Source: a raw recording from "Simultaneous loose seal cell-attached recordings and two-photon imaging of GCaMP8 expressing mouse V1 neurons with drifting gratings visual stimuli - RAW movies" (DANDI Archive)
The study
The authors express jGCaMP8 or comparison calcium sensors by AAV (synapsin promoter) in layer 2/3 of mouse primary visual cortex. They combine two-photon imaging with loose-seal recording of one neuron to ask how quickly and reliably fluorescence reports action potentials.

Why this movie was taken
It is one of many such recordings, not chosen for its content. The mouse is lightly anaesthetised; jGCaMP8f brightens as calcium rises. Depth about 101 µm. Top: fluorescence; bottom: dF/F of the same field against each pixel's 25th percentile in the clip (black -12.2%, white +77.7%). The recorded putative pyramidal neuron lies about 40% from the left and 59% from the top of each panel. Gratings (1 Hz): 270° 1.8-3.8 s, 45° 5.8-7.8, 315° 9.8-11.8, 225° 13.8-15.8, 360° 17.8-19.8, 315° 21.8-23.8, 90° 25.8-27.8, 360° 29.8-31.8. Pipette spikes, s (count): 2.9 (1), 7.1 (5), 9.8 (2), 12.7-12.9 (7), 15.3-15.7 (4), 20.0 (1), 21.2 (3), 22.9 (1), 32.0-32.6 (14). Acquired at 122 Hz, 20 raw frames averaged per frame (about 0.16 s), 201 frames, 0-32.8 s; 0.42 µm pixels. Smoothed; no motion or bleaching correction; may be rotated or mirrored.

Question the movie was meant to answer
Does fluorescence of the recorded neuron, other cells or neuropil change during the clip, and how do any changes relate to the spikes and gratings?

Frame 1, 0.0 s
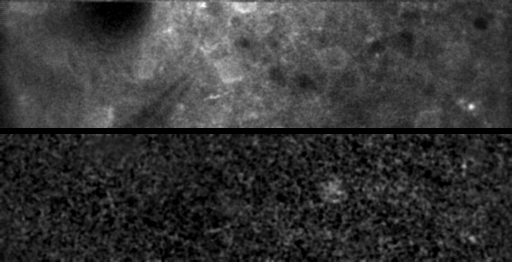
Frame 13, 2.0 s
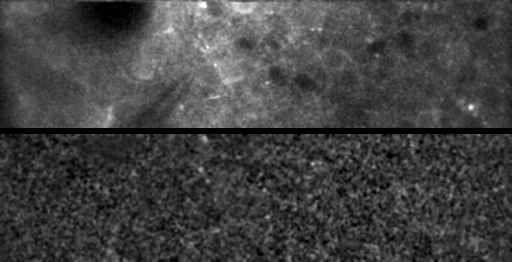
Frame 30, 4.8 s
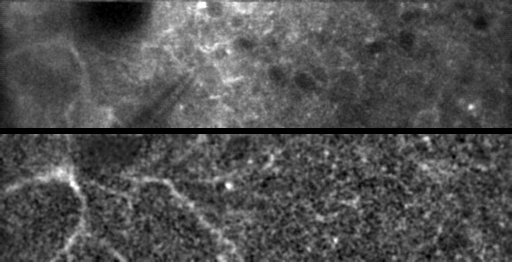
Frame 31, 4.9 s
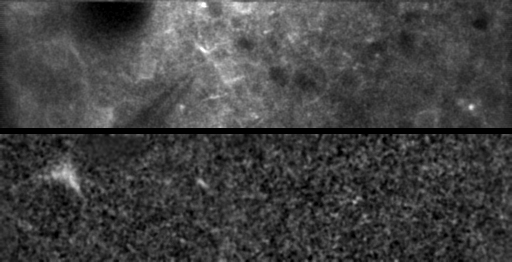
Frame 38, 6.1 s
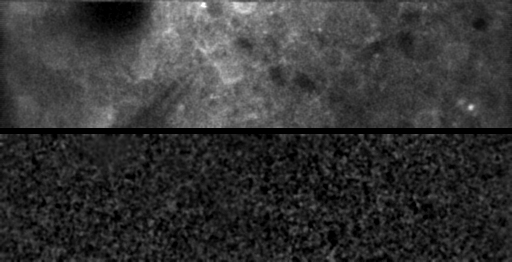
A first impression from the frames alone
A neuron that fires almost only when no grating is shown. Frames and notes: this soma's rises (0.0, weakly 0.8-1.1, 16.6-17.2, 20.7-20.8, 21.5-21.8, 28.4 and 28.9-29.0 s) all fall in blank periods, the 21.5 s bout running to the 315° onset. The one exception is a very weak rise at 10.0 s, 0.2 s into a grating. Gratings fill about half the clip. The notes called each event spontaneous and did not compare blank with grating time. Known: some visual cortex neurons are suppressed by contrast. Inference: the gratings may suppress this cell, perhaps through inhibition, with firing returning on the blank screen. Neighbouring bouts are not independent, so chance remains possible.

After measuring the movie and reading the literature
One neuron's flashes mostly miss the gratings
One mouse visual-cortex cell was bright in 27 of 103 blank-screen frames and 7 of 98 moving-grating frames, but it started new flashes in three of the eight gratings, and so few bursts in one 33-second clip could be chance.

The question is whether one ring-shaped neuron to the right of the recorded cell fires almost only when no grating is shown. Said first: new rises began in 3 of 8 gratings, chance could not be excluded by the standard timing tests, and no other movie opened shows this cell.

The cell and its calcium rises are real. A correlation map picks out a single cell body, and the rises fill its outline. The tissue moved by at most 0.3 pixel, and the direction survives with or without neuropil subtraction and with other baselines. Against 28 control positions, 27 of 103 blank frames and 7 of 98 grating frames are active.

The wording is too strong. The 10.0 s rise, during a 315 degree grating, is larger than the 28.4 s blank rise the reader listed. A second clear rise, at 2.95 s, and a weak one, at 17.9 s, were missed, and the 21.5 s bout continues about 0.3 s into the next grating.

Frames in a bout are not independent. By period, the strict threshold gives new rises in 4 of 9 blanks and 3 of 8 gratings; the looser one gives 7 of 9 and 3 of 8. By onset, P is 0.13 to 0.38; circular shifts give 0.08 to 0.20; allowing for the choice of cell gives 0.27. In favour, pairing each grating with the preceding blank gives 0.008 to 0.066, and a lag of about 0.3 s gives 0.01 to 0.02. That lag was chosen after seeing the trace. The 0.16 s averaging cannot create the events, but it blurs their edges, and the result depends on those edges.

Ordinary sparse firing in a cell that these gratings do not drive is the likeliest account (about 60%; inference). Suppression by gratings remains possible (about 25%). Activity after grating offset (about 12%) follows 4 of 8 gratings, one weakly, with p 0.12. What is seen is a blank-weighted trace in one cell in one clip; inhibition and cell type are untested.

The source passages read do not discuss this. The paper alternates 2 s grey with 2 s gratings and calls a cell responsive only if fluorescence increases. The nearest known result, PMC7591255, already describes suppressed-by-contrast neurons in mouse V1, with VIP cells a main source. Delayed reactivation (PMC4537103) and unresponsive cells (PMC7092962) are known too. Nothing new is established. The rest of this recording is the right test.

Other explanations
1. Genuine suppression by full-field high-contrast gratings (about 25%). For: 26% of blank versus 7% of grating frames active; phase means -0.017 to -0.024 at 0.5-2 s after grating onset, against +0.03 to +0.05 in the later part of the blank; post hoc lagged tests. Against: new rises in 3 of 8 gratings; unlagged and selection-corrected tests not significant. Needed tests that could not be run: contrast series, repeated trials per direction, 122 Hz spike inference, and the rest of this recording.
2. Offset or rebound activity (about 12%). For: peaks 0.56-0.86 s after grating end in 4 of 8 offsets (4.6, 16.6, 20.7, 28.4 s; 4.6 s weak). Against: no comparable rise after 7.8, 11.8 or 23.8 s; after the second 360 deg grating 0.058 by 32.8 s, where the first was followed by 0.28; offset shift test p 0.12.
3. Artefact of motion, neuropil subtraction, averaging, display scaling or vessel shadow (about 3%). Against: sub-pixel motion, soma-shaped events, same sign with no neuropil subtraction and with 10th- or 50th-percentile baselines. Averaging cannot create the events, but 0.16 s bins blur onsets and offsets: moving the stimulus edges by one or two bins changes p from 0.34 to 0.010. Vessel shadow was not measured; shadow shared with the surround would largely cancel.

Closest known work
PMC7591255 (nearest; opened by keyword): awake mouse V1 two-photon imaging; suppressed-by-contrast cells, defined as response to 80% contrast below blank, long described as 1-5% of visual neurons, with VIP cells a major source in V1. Same: less activity in high-contrast gratings than blank. Differs: awake, contrast series, many trials, known cell type; here anaesthetised, one contrast, one clip, type unknown. Left as new: nothing established.
PMC4537103 (opened by keyword): awake V1 L2/3 late reactivation hundreds of ms after a grating flash, lasting about 2 s. Same: possible delayed activity after a grating. Differs: 0.05 s flashes, patch clamp and Fura-2, proper statistics; here 4 of 8 offsets.
PMC7092962 (opened by keyword): states that two-photon studies find about half of mouse V1 neurons respond to gratings, and warns that vessel shadowing can give negative dF/F. Same: an undriven cell is ordinary. Differs: does not study blank-time events.

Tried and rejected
Drift and motion: at most 0.3 px. Saturation: 0.03% of pixels. Neuropil: r 0, 0.5, 0.7, 1.0 and three ROIs; direction unchanged. Baseline percentile 10 or 50: difference 0.042 or 0.036. Slow trend: thirds 0.011, 0.023, 0.003. Noise: 28 control positions. Single-bout dependence: smaller but remains without 19.8-22.3 s. Offset locking: p 0.12. Cell choice: corrected p 0.27 one-sided, 0.38 two-sided. Bin-edge shifts of -2 to +2 bins: p 0.34, 0.26, 0.17, 0.065, 0.010. Positive control: the same scan finds the recorded neuron (x201 y74, activity 17.7) and, in interneuron movie 826, strong grating preference (38 of 44 sites), though neuropil contributes there. Not possible: 122 Hz data, and other movies of this cell. CORRECTED from my first draft: the quiet interval holds in 5, not 6, of 8 gratings. The site count is 13 or 14 depending on registration details, and this cell is the most blank-biased by index only: two other sites have fewer grating-active frames, and one (x101 y115) has a lower p, 0.045.

